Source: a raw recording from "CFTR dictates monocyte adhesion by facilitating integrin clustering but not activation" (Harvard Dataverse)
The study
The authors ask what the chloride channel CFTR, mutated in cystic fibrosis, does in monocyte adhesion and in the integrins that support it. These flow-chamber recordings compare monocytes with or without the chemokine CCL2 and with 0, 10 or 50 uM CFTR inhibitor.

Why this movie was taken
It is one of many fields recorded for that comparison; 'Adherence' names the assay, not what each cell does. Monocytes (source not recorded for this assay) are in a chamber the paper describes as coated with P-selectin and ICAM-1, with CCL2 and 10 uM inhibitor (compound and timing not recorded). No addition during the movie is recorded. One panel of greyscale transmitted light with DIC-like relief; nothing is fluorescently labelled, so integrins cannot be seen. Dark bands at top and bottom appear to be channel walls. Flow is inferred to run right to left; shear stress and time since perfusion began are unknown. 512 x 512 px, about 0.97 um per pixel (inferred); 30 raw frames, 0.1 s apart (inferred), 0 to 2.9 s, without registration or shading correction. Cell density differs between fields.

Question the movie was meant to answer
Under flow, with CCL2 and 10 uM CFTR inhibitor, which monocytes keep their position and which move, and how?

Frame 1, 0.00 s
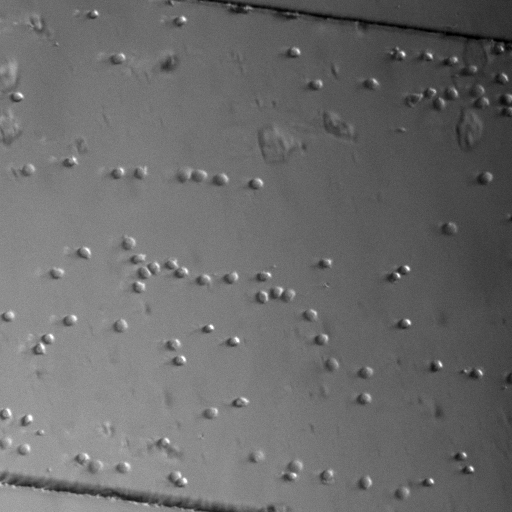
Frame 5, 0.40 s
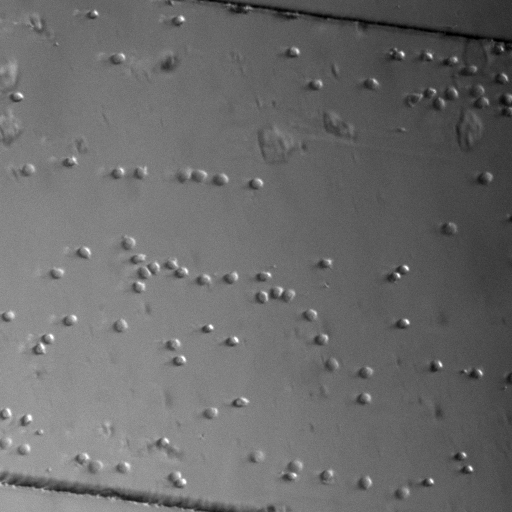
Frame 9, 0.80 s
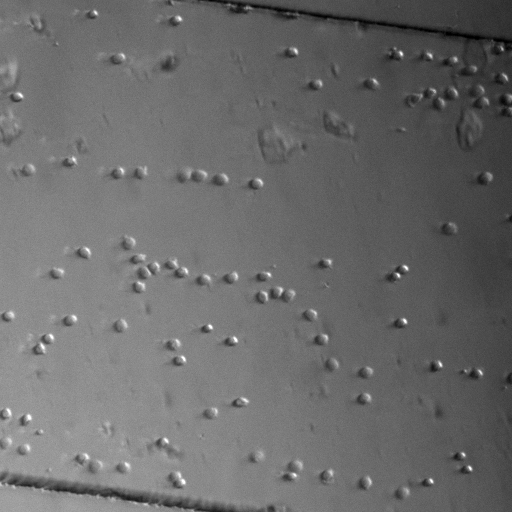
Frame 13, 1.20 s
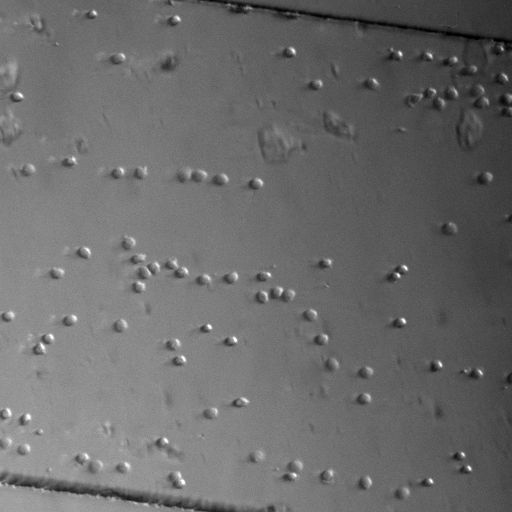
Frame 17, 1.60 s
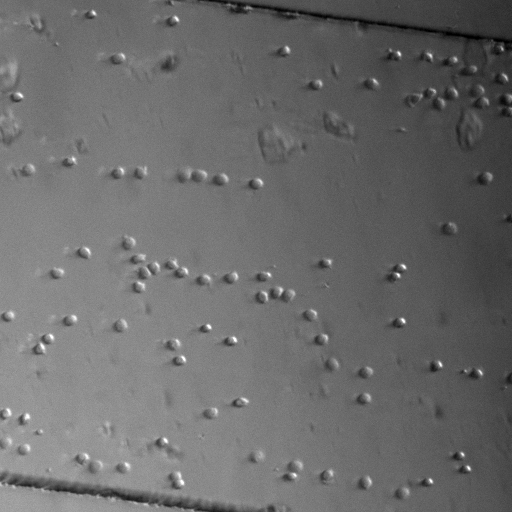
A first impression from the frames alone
The rolling monocytes look like a distinct, smaller and crisper subset, not a random sample of the captured cells. The frames show the clearest movers as compact cells with hard edges, while most string cells are broader and softer and do not move. The earlier outline measurement gave about 15% less median area for isolated movers (13 against 51 cells). By inference, either holders have begun to flatten and gained contact area, or the movers are another subset (for example with different CCR2 or PSGL-1 levels) or contaminating leukocytes. If the cells differ in type, the fraction holding would report sample composition as well as CCL2 and CFTR effects. Some compact cells hold, such as the lower member of the upstream pair, so size alone does not set grip. Cell height relative to focus could also produce the difference.

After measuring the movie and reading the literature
Rolling monocytes look rounder; most stationary ones look flattened
In three fields with the chemokine CCL2 and 10 uM CFTR inhibitor, the monocytes still rolling look compact and crisp (only 5 of 183 score as broad and soft) while most stationary ones look wide and soft (110 of 163), which fits cells flattening after they stop better than two kinds of cell, although no cell was seen making the change.

What could not be tested comes first. No cell was followed from rolling to flat: recordings last 2.9 s, and the three apparent stops in field 1 were tracker swaps onto held cells. There is no focal stack, cell marker or contact-area image, and no CCL2 field without inhibitor was opened. The flattening explanation is therefore inferred.

The observation is real. In the main movie the 11 movers are narrower and crisper than the 61 holders: width 0.75 of the holders', fine-detail contrast 1.27 times higher. Area is weaker evidence: 0.78 overall, but only an 8% borderline difference in isolated cells. The difference is present in frame 1 alone, and survives correction for position and pairing with the nearest holder. It repeats in the two other CCL2 fields with enough movers. Across these three fields, 5 of 183 movers and 110 of 163 holders score as broad and soft.

The rule has exceptions. The lower member of the upstream pair is compact but holds, and the fastest main mover is rather broad. In CCL2 field 6, which has one mover, only 15 of 40 holders are broad and soft.

A separate small cell type is not needed. In two chemokine-free fields, where 94-98% of cells move, 0 of 171 movers are broad and soft, also when judged against each field's own movers; 7 are wide but crisp. Had broad cells been part of the capturable sample, some should have rolled. The simpler account is that a monocyte is round while rolling and flattens once held: it widens, loses its bright highlight and shows internal texture. Compact holders would be recently stopped or not yet spread. A pre-existing type stays possible if it is not captured without CCL2, or if samples differ. Mixture fits did not settle it.

Imaging could contribute. These are raw, single-plane projections; no averaging was needed for the per-cell measurements. Focus changes sharpness, but round and flat cells lie side by side, and blurring rollers does not reproduce the holders' width and dark lobe. Gaussian blur is only a proxy. The 2.9 s excerpt also means 'holder' is a short-term label.

Flattening after arrest is known: mouse neutrophils on E-selectin, ICAM-1 and CXCL1 gain area over minutes (PMC11658764). What is left is a modest, single-day observation in monocytes: in these fields, shape in one frame largely separates rollers from most held cells, and size should not be read as cell type. The source paper could not be opened.

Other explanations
1. Pre-existing larger cell type that preferentially holds (about 15%). For: strong within-field separation; holder size is variable; no transition seen. Against: no broad roller among 171 chemokine-free movers. It survives if such cells are not captured without CCL2, or samples differ.

2. Focus or height artefact as sole cause (about 7%). For: hf and contrast depend on focus; holders differ between fields (median sv 2.9 to 3.4). Against: nearest mover-holder pairs 33-45 px apart differ; position regression keeps the effect; Gaussian blurring of field-1 movers to the holders' hf (0.227) gives sv 2.73, su 3.78, dark lobe 0.36 against 3.30, 4.26, 0.42. This is only a proxy for defocus; a focal stack was not available.

3. Segmentation, debris, touching cells (<3%). Debris did enter the first holder set; the effect remains after removal and, for width and sharpness, in isolated cells.

4. Motion blur (<1%): would soften movers.

5. Contaminating small leukocytes as movers (about 3%). CCL2 movers resemble the main rolling population without chemokine, but identity is untested.

6. Dead or long-stuck cells: may contribute some very faint holders in field 1; share unknown.

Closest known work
Nearest: PMC11658764 (opened by passages): mouse neutrophils in E-selectin/ICAM-1/CXCL1 flow chambers; bright-field area and perimeter rise gradually over 10 min. Same: spreading after chemokine-supported adhesion on a selectin plus ICAM-1. Differs: neutrophils, a time course, no comparison with rollers, no CFTR inhibitor. Left as new: only the single-frame contrast between rolling and held monocytes in these fields.

PMC13685610 (opened by passages): integrin outside-in signalling after firm adhesion changes leukocyte shape and supports spreading. No such measurement found in the passages.

PMC6471475 (opened by passages): review; circulating neutrophils are almost spherical and flatten within about 100 s.

PMC3656870 (abstract only): THP-1 arrest with MCP-1/VCAM-1; tethers, not outline.

The searches returned no paper that sorts monocytes by size into rollers and holders.

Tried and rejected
- Half-maximum area exaggerates the difference because bright movers shrink it; not used. Gyration radius is contaminated by neighbours.
- Holder size against field number: not monotonic, time order unknown.
- Speed against size among movers: main sv rho 0.74 (p=0.004, before debris removal), field 1 rho 0.20 (p=0.005), chemokine-free field 1 rho -0.06. Among movers, larger ones are if anything faster, which does not support 'smaller means more mobile'; not claimed further.
- Stops: three flagged in field 1, all tracker swaps; two in chemokine-free fields lie at the image edge and were not used.
- sv<2.7 alone catches 92% of movers in field 1 but 64% in main; it does not transfer well. Own-field thresholds were therefore added.
- sv above 1.2 times the field's median without the softness criterion: 7 of 171 chemokine-free movers are wide but crisp.
- Chemokine-free stationary objects: two of the three scored broad are smudges or debris, the third looks like a compact cell.
- Inhibitor effect: no opened CCL2 field lacks inhibitor.

